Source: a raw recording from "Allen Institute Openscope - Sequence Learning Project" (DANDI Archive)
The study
Head-fixed mice on a running wheel passively watch three 2 s natural movie clips (A, B, C) while two-photon microscopy images four visual cortical areas at two depths each. Random-order sessions come before and after training with the fixed sequence A-B-C. It asks whether cortical neurons come to predict a learned sequence, and whether this is common to several areas.

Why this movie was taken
One excerpt of many, not chosen for its content; a random-order session after 4 training sessions, 69 min in. Awake female mouse 686385 (Cux2-CreERT2;Camk2a-tTA;Ai93), anteromedial visual cortex (AM), 180 µm deep. GCaMP6f in upper-layer excitatory neurons brightens when a cell fires. Left: fluorescence, fixed contrast. Right: dF/F against each pixel's clip median, 0% black to 51% white; speckle is noise. 161 frames, about 0.37 s apart (4 raw frames averaged), 0 to 59.58 s; 1.2 µm pixels; single plane, motion-corrected, smoothed. Onsets (s): A -1.2; grey 0.8, 2.8; A 4.8; B 6.8-10.8; C 12.8-16.8; B 18.8; C 20.8-24.8; grey 26.8; C 28.8; grey 30.8; A 32.8; C 34.8; B 36.8; C 38.8; B 40.8, 42.8; A 44.8, 46.8; grey 48.8; C 50.8; A 52.8; C 54.8; A 56.8; C 58.8 (ranges: every 2 s). Running (cm/s, 3 s means from 0 s): 0 0 0 0 0 0 0 7 50 56 41 54 18 0 0 37 56 47 52 24.

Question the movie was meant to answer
Which cells, if any, change in fluorescence, when, and is there any relation to clip, grey screen or running?

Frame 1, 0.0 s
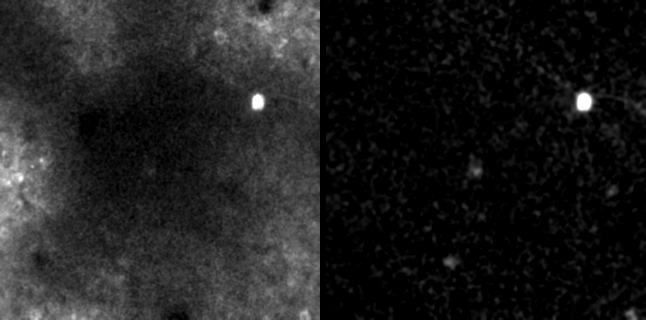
The system is a patch of layer 2/3 in area AM, a higher visual area, where excitatory pyramidal neurons express GCaMP6f. When one of these cells spikes, voltage-gated channels admit calcium, which binds the sensor and brightens the soma and nearby dendrites. The signal rises quickly but takes several tenths of a second or more to fade, so it follows bursts better than single spikes. In other work, upper-layer firing is sparse, and visual input, locomotion and arousal all shape it. The experiment asks whether these cells respond to particular clips, to grey or to running, here after training on A-B-C but with the order shuffled.

Clip A has been on for 1.2 s and the mouse is still. One neuron is already strongly active, its soma saturated in both fluorescence and dF/F, with a faint thin process, probably a dendrite, leaving it. A few other cell-sized spots sit weakly above their medians, while most of the tissue is at baseline. The broad dark centre is probably the shadow of overlying vessels or weak labelling, so silence there is hard to interpret. The bright cell's response began before the movie, so one frame cannot separate a response to A from spontaneous bursting.

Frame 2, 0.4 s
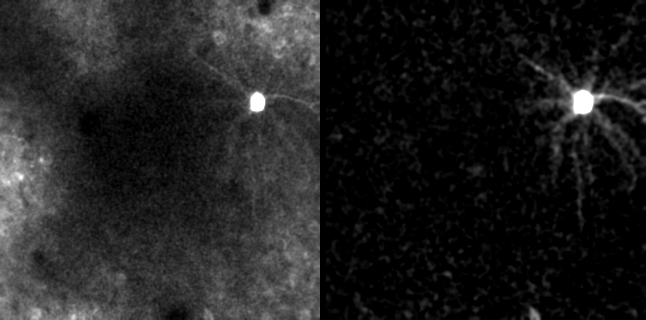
The bright neuron has fired harder, and calcium now fills its whole visible dendritic tree. At least six processes radiating from the soma rise above baseline almost together, some reaching more than 100 µm, where a moment ago only one was faintly visible. Because the soma was already saturated, the dendrites are the better gauge of this added activity. The near-simultaneous rise in branches on all sides suggests a burst of spikes travelling back from the soma and opening dendritic calcium channels; input to one branch would light that branch alone. Dendritic spikes could add to it, but each frame averages 0.37 s, too slow to show where the signal began.

The neighbours did not join in. The weak spots seen earlier have faded, with only a small patch brightening at the lower edge, so this is one cell's burst rather than a population event. It comes late in clip A, before grey, in a still mouse, so running is not needed; a link to A needs repeats.

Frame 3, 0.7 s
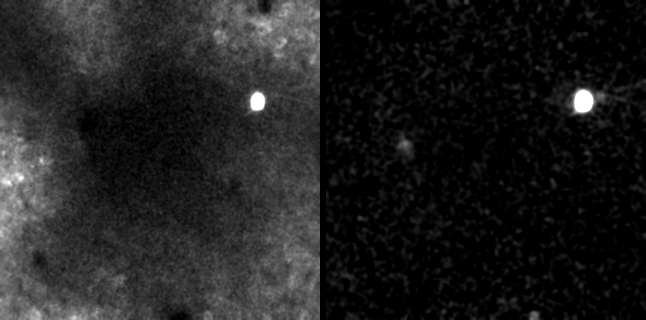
The neuron's burst has ended or slowed sharply, and calcium has drained from its dendrites within about one frame. Branches on all sides fell back near baseline together, leaving only a weak remnant at the base of the thick process and faint traces further along it. Thin dendrites have much membrane for little volume, so pumps and exchangers probably clear them faster than the soma. The soma still looks full, but it is saturated, so it could be falling unseen or still firing at a lower rate. A small shift in depth could also hide thin branches.

Elsewhere, a weak soma-sized patch has appeared at the left edge of the dark centre, perhaps a second cell starting to fire, while the lower-edge patch is fading. The dendrites dimmed around the change from A to grey, probably too early to be a response to grey, since visual input takes tens of milliseconds to reach cortex.

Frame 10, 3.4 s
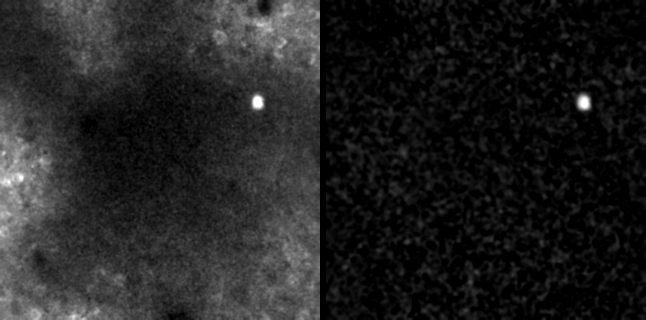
The intensely active neuron is recovering. Through grey, calcium leaves its soma steadily, with no rebound, and its dendrites stay at baseline. The shrinking saturated area, now a small spot with soft edges, shows a fall that was hidden before. Recovery takes over 2 s and is incomplete, slower than GCaMP6f usually fades after a few spikes. The soma probably holds a large calcium load in a big volume with little membrane for pumping; continued low-rate firing could also slow it.

A second neuron, beside a probable vessel near the upper edge, fired a strong burst. Its soma brightened abruptly about 0.3 s after A gave way to grey, stayed bright for about 0.8 s, then faded to baseline by about 2.6 s. The restart of grey at 2.8 s did not excite it again. This timing fits a response to A's offset or its last frames, but one event could be spontaneous. The mouse is still, so running did not drive it. A cell cut off by the image border in the bottom-left corner also rose at 2.2 to 2.6 s, late in the first grey, with no image change nearby.

The patch beside the dark centre only flickered weakly, so my suggestion that a cell was starting to fire there is not supported.

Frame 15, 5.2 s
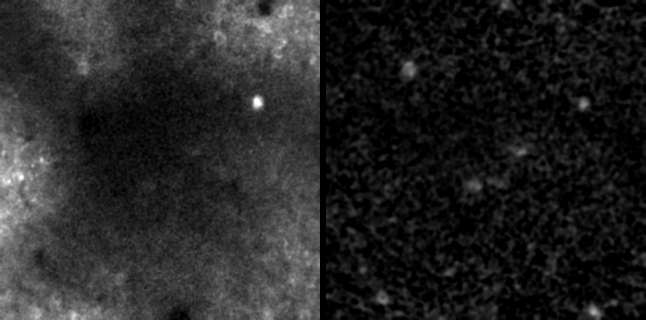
Several neurons are now weakly active together, about 0.4 s after clip A replaced grey. One soma above the dark centre, patches within it and spots near the lower edge rise above their medians in the same frame, after near-silence at clip onset. This timing suits a visual onset response in a still mouse, each cell probably firing a few spikes, but one faint frame needs repeats; a slight depth shift could mimic some of it. If the central patches persist, the dark area contains responsive labelled cells or processes.

Before this, during grey, a neuron near the lower left fired a brief burst alone. It peaked at 3.7 s, about 0.9 s after the second grey period began, and was near baseline by 4.8 s, as expected when calcium clears after a short burst. With no image change nearby, it was probably spontaneous.

The first neuron keeps losing calcium through A's onset, so it is not driven by the clip's opening; its earlier burst came late in A, which is still untested.

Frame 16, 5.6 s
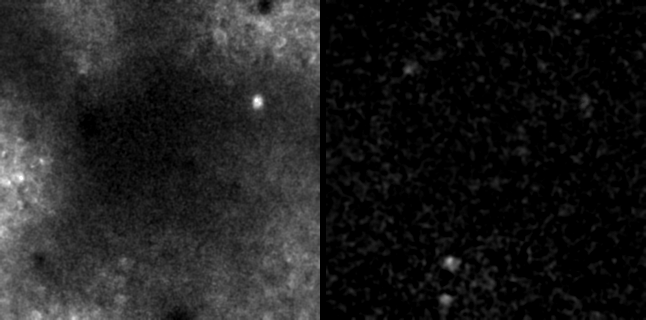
Activity has moved to different neurons within clip A instead of building in the cells that lit up near its onset. Two somata near the lower edge, about 45 µm apart, now rise well above their medians, about 0.8 s into the clip, where neither stood out one frame ago. The upper one was also weakly raised 1.2 s into the first A, at the start of the movie, and then faded. Its two A responses make a feature in the middle of A a possible driver, but spontaneous firing is still possible until more repeats. Its lower neighbour was silent that time. The mouse is still, so running is not the cause.

The soma above the dark centre is fading, as expected after a few spikes. The central patches have sunk into the noise, and the weaker speckle shows that the diffuse signal fell too. This weakens my case for responsive cells there: a brief diffuse brightening of the whole field is as likely.

The first neuron has come down close to its clip median but remains the brightest soma in raw fluorescence. Its median is therefore high, from frequent activity or strong GCaMP6f labelling, so reaching it does not prove silence.

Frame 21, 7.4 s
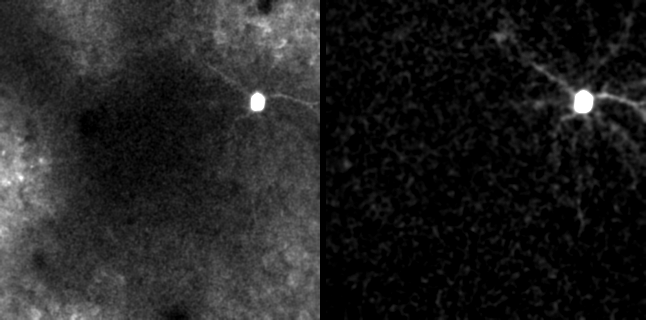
The strongly active neuron has fired a second large burst, this time soon after clip B replaced A at 6.8 s. Its soma rose modestly about 0.3 s into B, then saturated one frame later as calcium filled dendrites on all sides, probably again by spikes travelling back from the soma. The soma-first rise fits a few spikes growing into an intense burst, though a burst starting late in the earlier frame's averaging window would look similar.

This A presentation weakens the idea that late A drives the cell: around 1.6 s into the clip, when its dendrites filled last time, the soma stayed near its median. A response to B's opening, or to the change of clip, is now possible, but so is spontaneous bursting; the B onsets at 8.8 and 10.8 s will test this. The mouse is still, so running is not needed.

The two lower-edge neurons returned to baseline by 6.3 s, consistent with short bursts, and no neighbour clearly joins this one.

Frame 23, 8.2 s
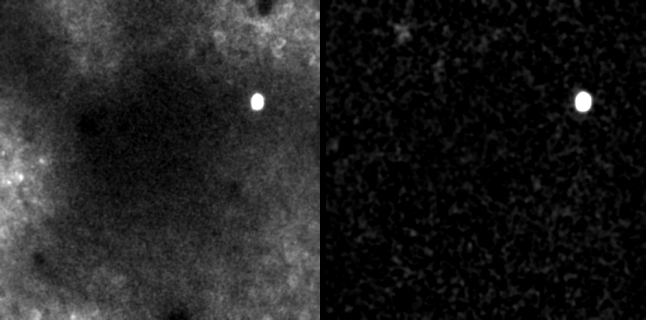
The large burst has stopped or slowed sharply while clip B is still playing, so the neuron answered at most a brief part of the clip and not its whole 2 s. Calcium left most of its dendrites within one frame, lingered at the base of the thick process, and is now near baseline there too. The same order followed the first burst, with thin branches clearing before the thick one and both before the soma. That repeat favours dendrite geometry setting the clearance rate, and makes a depth shift a less likely explanation. The soma is still saturated, but its saturated area has begun to shrink, so its calcium is probably falling, although some low-rate firing could continue.

A weak soma-sized patch in the labelled tissue above and left of the dark centre has stood out for two frames, since about 1 s into B. It may be a second cell firing a few spikes, or local neuropil. The mouse is still, so running drives neither.

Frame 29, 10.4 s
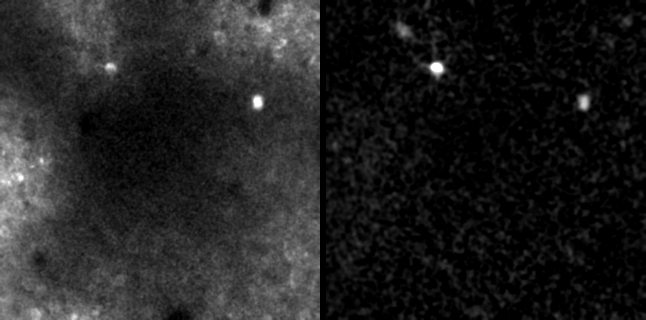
Two neurons have now fired late in clip B on two successive presentations, the first repeated stimulus timing here. The soma at the upper edge of the dark centre brightened within 1.8 s of the first B onset and returned to baseline by 9.7 s. It then fired harder by 1.6 s into the second B, with calcium entering a short stretch of process. The weak patch above and to its left also returned, peaking 1.3 s into B, close to its earlier timing. That repeat makes it more likely a responsive cell than passing neuropil. Both may be driven by features in the second half of B, but two repeats could still be chance; the B that starts at 10.8 s tests this.

A third cell, at lower left, rose at 8.9 s, just as the first B ended and the second began, and faded within two frames. B's last frames or the change of clip could drive it.

The strongly active neuron did not burst when B restarted at 8.8 s, and its soma kept losing calcium. This weakens B's opening as a sufficient trigger, although the A-to-B change, adaptation or spontaneous bursting remain possible. The mouse is still throughout.

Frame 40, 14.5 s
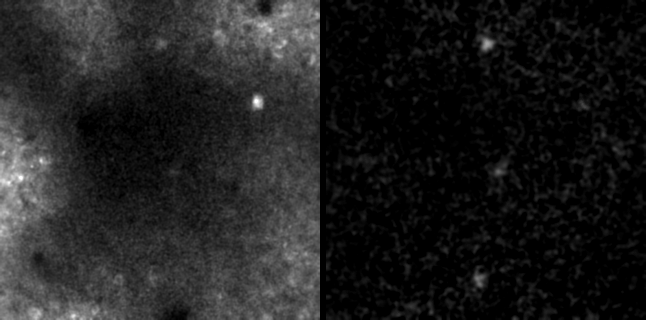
A late-B response has now held for a third presentation, so clip B is probably driving the neuron at the upper edge of the dark centre. Calcium from its second-B burst had cleared by 11.9 s, then its soma saturated again at 12.7 s, about 1.9 s into the third B. It fell sharply one frame later and was at baseline by 13.8 s, as expected after a short burst. The patch above and to its left also returned, from about 1.1 s into B, which supports a responsive cell. The lower-left cell rose again as this B ended, at 13.0 s, and more weakly as the second B ended, so it may follow B's last frames. The first two Bs were followed by B and this one by C, so these responses do not need a particular next clip and look more like feature driving than prediction. The B at 18.8 s is the next test.

The strongly active neuron did not burst at the third B onset either, and has drifted back close to its median.

During C, the field was quiet at 13.8 s. By 14.5 s, weak activity rose in a soma above the dark centre, in a patch within it and near the lower edge. These are not the cells of the A-onset group, whose members lie elsewhere, so they say nothing about whether that response was specific to A. The mouse remains still.

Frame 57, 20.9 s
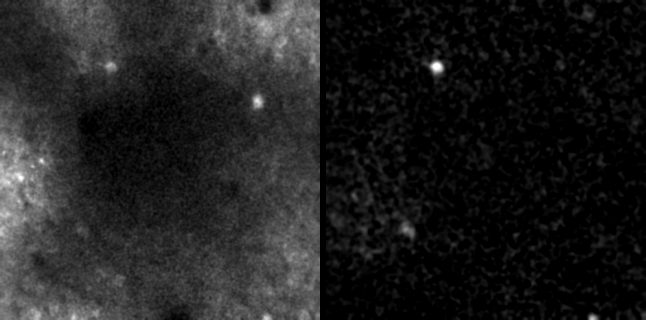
Clip B has now driven the neuron at the upper edge of the dark centre on a fourth presentation. Its soma was at baseline 0.9 s into B, strongly bright by 1.7 s and still bright now, 0.1 s into C, so it fired before C began. Earlier Bs followed A or B and this one followed C, so the cell probably responds to a late feature of B, whatever came before. That favours feature driving over a learned A-B-C prediction. The weak patch above and to its left also returned, peaking about 1.3 s into B, and the lower-left cell is rising again at B's end.

Other cells fired in this B. An upper-edge neuron, silent at the start of earlier Bs apart from a weak rise at 9.3 s, fired strongly at 19.0 s, 0.2 s into B; the change from C to B could be its trigger. A neuron at the bottom edge rose from B's start, held a large calcium signal from 0.9 to 1.7 s into B, and has now lost most of it. I saw no such burst in earlier Bs, so its link to B is unsupported.

The weak group seen late in the first C did not return at a similar time in the third, which weakens a C response. The strongly active neuron rose only weakly, 0.6 s into B. The mouse is still.

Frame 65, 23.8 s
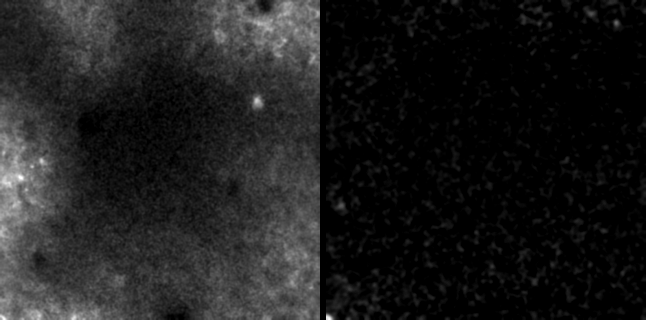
The late-B neuron at the edge of the dark centre stopped firing at about B's end, and clip C did not sustain it. Its soma dropped to a faint remnant by 21.2 s and was at baseline by 22.0 s, with no rebound in either C. That supports a brief response to late B. The lower-left cell, raised again at the B-to-C change, as at the ends of earlier Bs, faded with it. The bottom-edge neuron fell at first, then fired again at 21.6 s, 0.8 s into C, and was near baseline by 22.3 s. Having fired in both B and C, it does not look specific to B.

The cell in the bottom-left corner became active again at 22.7 s, was weaker through 23.5 s and strongly bright again at 23.8 s, suggesting repeated bursts, though the image border cuts it off, so small tissue shifts could mimic part of this. Its rise came close to the C-to-C change, so a link to late C or the new onset is untested.

Running also begins in this period (mean 7 cm/s for 21 to 24 s), so locomotion could help drive the corner cell, but it also rose at 2.6 s in a still mouse. There is no population-wide rise yet; the strongly active neuron stays near or below its median.

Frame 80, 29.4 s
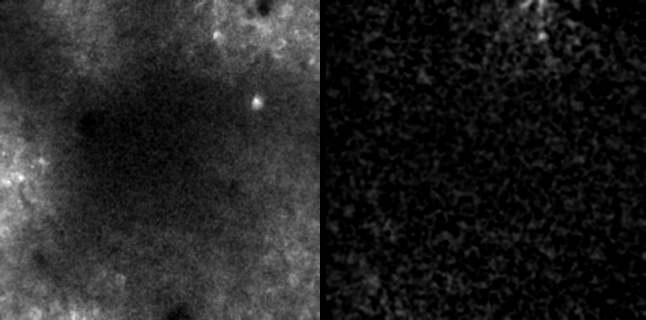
Fast running has not recruited the population: different neurons still fire brief, separate bursts, although the mouse now averages 50 to 56 cm/s. The corner cell was back at baseline by 24.6 s as the mouse sped up, which weakens locomotion as its sustained driver. The strongly active neuron stays near its median, and the late-B neuron is silent through C and grey, consistent with its preference for B.

The neuron beside the vessel, near the upper edge, fired when a clip gave way to grey for a second time. Its soma was bright by 0.4 s after C ended, saturated at 0.8 s, then fell to a faint remnant by 28.3 s, still in grey. It had fired 0.3 s after the first A-to-grey change in a still mouse, but not when grey followed grey. That favours a response to the end of a clip, whichever clip it was, over running or chance.

Another soma in this tissue fired sharply at 29.0 s, 0.2 s into C, and was already fading at 29.4 s. A diffuse brightening peaked as it faded. Brightening of similar size also followed clip changes while the mouse was still, so running need not cause it. It adds nearly the same light to bright and dark tissue, so stray screen light or out-of-focus fluorescence could contribute as well as neuropil.

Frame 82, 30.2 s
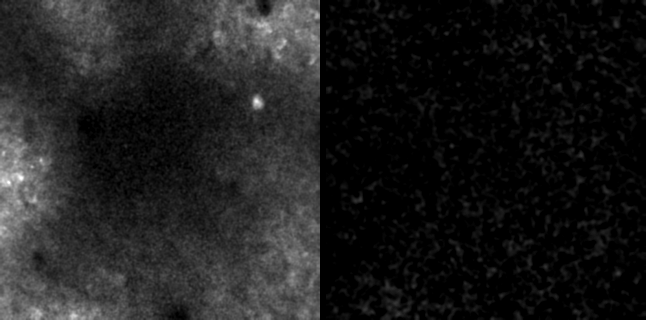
The brief rise across the tissue during running did not last, so clip C has not put the population into sustained activity. The diffuse signal and the upper-edge soma both fell to near baseline within two frames, while C continued and the mouse kept running fast (means 56, then 41 cm/s). That soma was a filled bright spot during its burst and is a ring again now, as it was before. A ring is how GCaMP6f looks at rest, filling cytoplasm around a dark nucleus, so its return needs no change in the slice through the cell. The neighbouring cells also keep their shapes and positions through the run. A short burst of spikes that has ended is therefore the simpler reading, although a small depth shift cannot be excluded in a single plane.

A small crescent in the densely labelled tissue at the left edge brightened alone about 1 s into C, then nearly vanished. It may be one cell's short burst, but a bright cell's edge moving slightly would look similar. The strongly active and late-B neurons stay at or below their medians.

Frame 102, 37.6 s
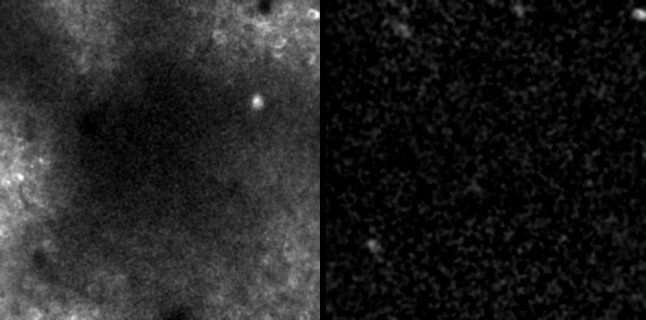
Clip A has probably driven the same lower-edge neuron again, now in a running mouse. It rose by 0.7 s into A, saturated at 1.1 s while a weaker patch just beneath it rose, and by 35.0 s both were at baseline, as after a short burst. The saturated soma is the one that fired 0.8 s into the A at 4.8 s, while the mouse sat still; the patch beneath it is a different cell from its neighbour then. The repeat favours a mid-A feature over spontaneous firing, and the A at 44.8 s tests it.

Before A, during grey and fast running, several separate neurons fired close together. The upper-edge soma that fired at 29.0 s fired its largest burst at 32.0 s, with calcium in a long process, as a cell near the strongly active neuron flashed. The neuron beside the vessel was raised from 30.9 to 32.8 s, a third clip-to-grey change. This cluster had faded by mid-A, so running still recruits no sustained population activity.

The weak patch above and left of the dark centre is also back, 0.8 s into B, close to its earlier timing, so its B response probably survives running, which is now slowing. At 37.2 s an upper-right corner soma fired, with the upper-edge neuron that also fired near the start of the fourth B. A lower-left cell, active in grey at 31.7 s, fired again at B's start, so it is not clip-specific.

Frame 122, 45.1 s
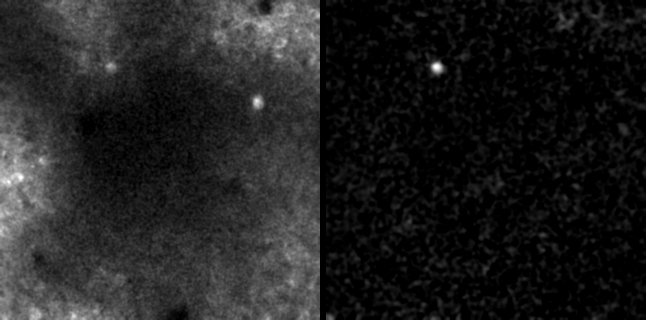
Clip B has now driven the late-B neuron on all seven presentations, so this is the movie's strongest stimulus link. Its soma was strongly bright 1.9 s into the fifth B and 1.7 s into the sixth. In the seventh it was quiet 1.1 s into B, peaked at 1.9 s, and is still bright now, 0.3 s into A, with calcium carried over from late B. It fires whether B is followed by B, C or A, and whether the mouse is still or slowing from a run. That fits a late visual feature in B better than prediction of a particular next clip.

The patch above and to its left peaked earlier, about 1.2 to 1.5 s into these three Bs, so the two cells probably follow different moments of B.

The strongly active neuron rose weakly through C from 39.1 s, peaked as C gave way to B at about 41.0 s, and faded by 43.9 s without visible dendritic calcium. A rise that began in C further weakens B's onset as its trigger.

The upper-edge neuron that fired at 19.0 and 37.2 s fired again at 41.0 to 41.3 s. All three times it was active within about 0.5 s of a change from C to B. It was weaker, at 43.2 s, when B followed B, so it may respond to B's opening after a different clip, or to that change.

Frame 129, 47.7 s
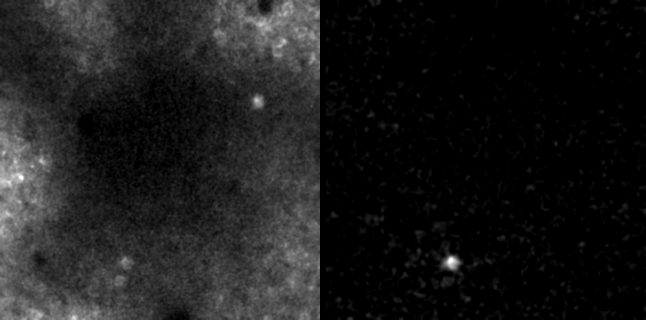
Clip A is probably driving a lower-edge neuron at a consistent moment. Its soma rose faintly 0.6 s into A, peaked at 1.0 s, and was back at baseline by 46.9 s. When A restarted it repeated the sequence, faint at 0.5 s and strongly bright now at 0.9 s. With the earlier responses of the same soma at 0.8 and 1.1 s, all four As whose middle was filmed have driven it. That fits a mid-A visual feature, whether B, grey or another A came before and whether the mouse is still or running (mean 37 cm/s now). The weak partner beneath it is less reliable.

The late-B neuron fell to a trace by 45.4 s and ignored A, so clip preferences differ between cells.

The corner soma flared at 45.4 to 45.8 s and faded, around the return of running as at 22.7 s. Locomotion or tissue shift remains possible, but its similar rise at 2.6 s came in a still mouse.

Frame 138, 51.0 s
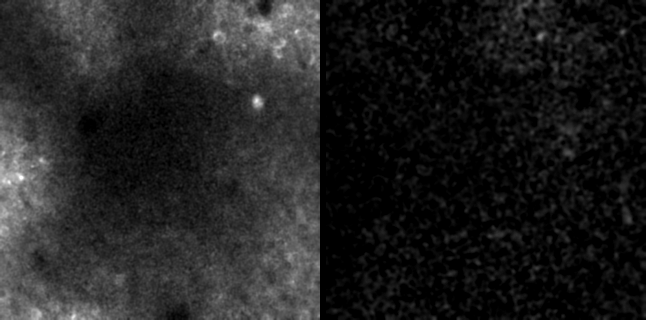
Clip A's activity has passed from the mid-A neuron to other cells. The lower-edge mid-A soma fell to a remnant by 48.4 s and to baseline by 48.8 s, while A still played, as after a short burst. A bottom-edge neuron then rose late in A, saturated as grey began and cleared by 49.9 s. It lies about 70 µm along the edge from the cell that fired in the fourth B, so it is a different neuron. It had also risen late in A at 0.4 s and 34.6 s, so it may follow a late-A feature, though the border cuts it off.

About 0.4 s into grey, the soma beside the vessel rose again and stayed raised for about a second. This is the fourth change from a clip to grey, twice after A and twice after C, and the same cell has risen at all four. A response to the end of a clip is now well supported; running is not required, since the first came in a still mouse.

The strongly active neuron stays at its median. A diffuse patch about 35 µm from its soma brightened from 49.2 to 50.3 s, perhaps an out-of-focus cell or local neuropil. Upper-tissue haze grew only slightly in grey and mostly after C began, as at earlier clip changes at rest, so running (mean 56 cm/s) need not explain it.

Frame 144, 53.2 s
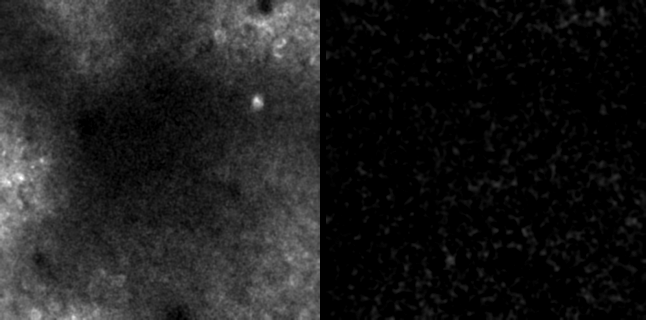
Two neurons have fired brief, separate bursts in mid-C, and the tissue has then gone quiet through the start of A, although the mouse is still running fast (mean 47 cm/s). The lower-left soma that fired at 31.7 and 37.2 s rose weakly 0.6 s into C and more clearly at 1.0 s. Its clear bursts have come in grey, B and C, always while the mouse was moving, so locomotion may matter more to it than the clip. At that moment a soma beyond the strongly active neuron, near the tissue's edge, brightened abruptly. One frame later only a faint remnant of it remained. GCaMP6f can fade this fast after a few spikes. The diffuse haze sank too, but the tissue's structure stayed in register, so a depth shift has no clear support. The edge cell did not fire like this in earlier Cs, so its link to C is unsupported.

The haze was gone by 52.5 s, before A began, so fast running alone does not sustain it. Now, 0.4 s into A, the weak group seen at 5.2 s is absent, which weakens an A-onset response. The mid-A neuron is only just rising, ahead of its usual peak.

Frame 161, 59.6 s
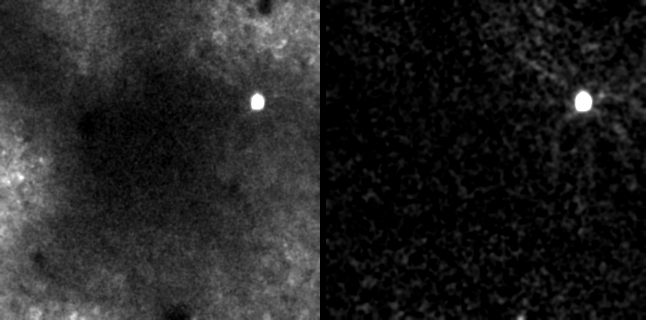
The strongly active neuron has fired a third large burst. It showed nothing above its median at 58.5 s, rose weakly 0.4 s into C, and is saturated at 0.8 s. Calcium is visible in processes on several sides, though some of the surrounding haze may be neuropil. The soma again rose before the dendrites filled. It was quiet 0.7 s into the previous C, which also followed A. Its large bursts have now come during A, B and C, in a still mouse and in one averaging 24 cm/s, so spontaneous or state-dependent bursting fits better than a clip response.

The mid-A neuron fired in both remaining As. It peaked 0.8 s into one and 0.9 s into the next, then faded through each clip's end. It has now responded in every A whose middle was filmed, and these are the first two that followed C. Its partner beneath rose with the last response. The late-A neuron at the bottom edge also rose weakly as the last A ended.

Overall, late B and mid-A have the best-supported cells within clips, and the neuron beside the vessel marks the change from clip to grey; running never recruited sustained population activity.

